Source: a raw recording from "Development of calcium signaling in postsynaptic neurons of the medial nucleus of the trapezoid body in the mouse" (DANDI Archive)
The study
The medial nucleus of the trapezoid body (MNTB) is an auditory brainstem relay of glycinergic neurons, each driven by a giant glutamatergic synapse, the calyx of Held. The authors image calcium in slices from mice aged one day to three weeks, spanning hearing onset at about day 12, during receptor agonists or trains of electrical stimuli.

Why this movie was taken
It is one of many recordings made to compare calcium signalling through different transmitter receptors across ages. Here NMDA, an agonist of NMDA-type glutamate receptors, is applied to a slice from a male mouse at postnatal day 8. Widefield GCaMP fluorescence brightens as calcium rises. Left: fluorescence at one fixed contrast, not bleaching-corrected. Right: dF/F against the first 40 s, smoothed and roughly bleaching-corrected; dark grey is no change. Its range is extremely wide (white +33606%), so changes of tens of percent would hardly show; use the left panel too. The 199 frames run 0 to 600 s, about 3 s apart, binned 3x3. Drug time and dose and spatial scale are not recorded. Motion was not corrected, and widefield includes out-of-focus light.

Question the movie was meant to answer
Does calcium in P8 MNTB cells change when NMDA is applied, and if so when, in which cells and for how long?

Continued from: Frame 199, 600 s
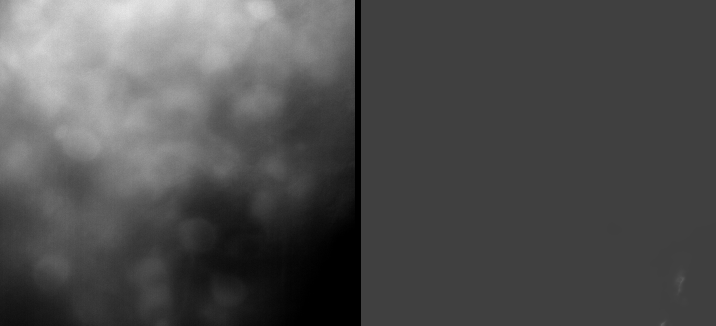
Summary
MNTB principal neurons normally receive glutamate from a calyx of Held. NMDA receptors admit calcium, and depolarisation relieves their magnesium block and can recruit voltage-gated calcium channels; pumps, exchangers and organelles then clear the load. GCaMP reports the balance.

Most neurons stayed near rest until about 150 s, although single cells showed brief or slow changes of their own, such as a one-frame transient at 18 s. A few cells led: one packed soma from 115 s, then at 145-152 s the compact edge cell, a small process-bearing cell at the dark border and an isolated flank soma. From 152-155 s packed somata, sparser somata and neuropil rose together. Entry outran removal for roughly half a minute; cells within the recording's range peaked at 176-182 s. About half of the rise was gone by 270 s, and the decline continued slowly to 600 s without a second rise. This fits NMDA-driven entry followed by weaker drive and slow clearance. Early decline was far faster than the pre-response fade; by the end the two were similar, so bleaching and progressive defocus, which left few original somata recognisable by 439 s, make the late tail uncertain.

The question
The movie answers partly. Calcium very probably rose in most visible P8 MNTB neurons. Somata not clipped at the recording's ceiling brightened by about 60-85%, in sparse as well as packed tissue; about a quarter of the field clipped, so its peak is unknown. The angular cell brightened by about a third, mostly matching the haze around it. The visible response lasted minutes, and by 600 s the field was near its earlier brightness. Its end cannot be timed, because bleaching should have left it dimmer and focus changed. An AMPA recording from this animal and another P8 NMDA slice also began to rise at about 150-160 s, which fits a common drug-delivery time. Without the drug time or a blocker in this slice, attribution to NMDA remains inferred. The dF/F panel shows mainly a stray-light artefact.

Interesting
1. Recruitment was staggered: scattered leaders at 145-152 s, then most cells starting nearly together but reaching half of their local rise between about 164 and 173 s. They may cross a depolarisation threshold individually, or receive NMDA unevenly. Confidence in the order is moderate to high, in its cause low. Local NMDA puffs in low magnesium, with and without calcium-channel blockers, would separate these.

2. Recovery took minutes, far longer than the rise. Lingering agonist or mitochondrial calcium return could sustain it. Confidence in a slow decline is high, in its cause low. Timed washout, an NMDA antagonist added at the peak, mitochondrial uptake block and a calcium-insensitive reference dye would test this.

3. The bright angular cell gained little beyond its surroundings. In P8-12 cortical slices, bright GCaMP-filled neurons are injured and do not join evoked activity (PMC11232372), which would fit; strong expression or another cell type could too. Confidence is moderate that its own response was weak, low on why. A viability dye, a ratiometric indicator and post hoc staining would help.

4. The slice's drift sped up about fivefold just after the peak, and similarly accelerated in other agonist recordings. Cell swelling or a bath-flow change could cause it. Confidence in the movement is high, in its cause low. A vehicle switch and a volume marker would separate them.

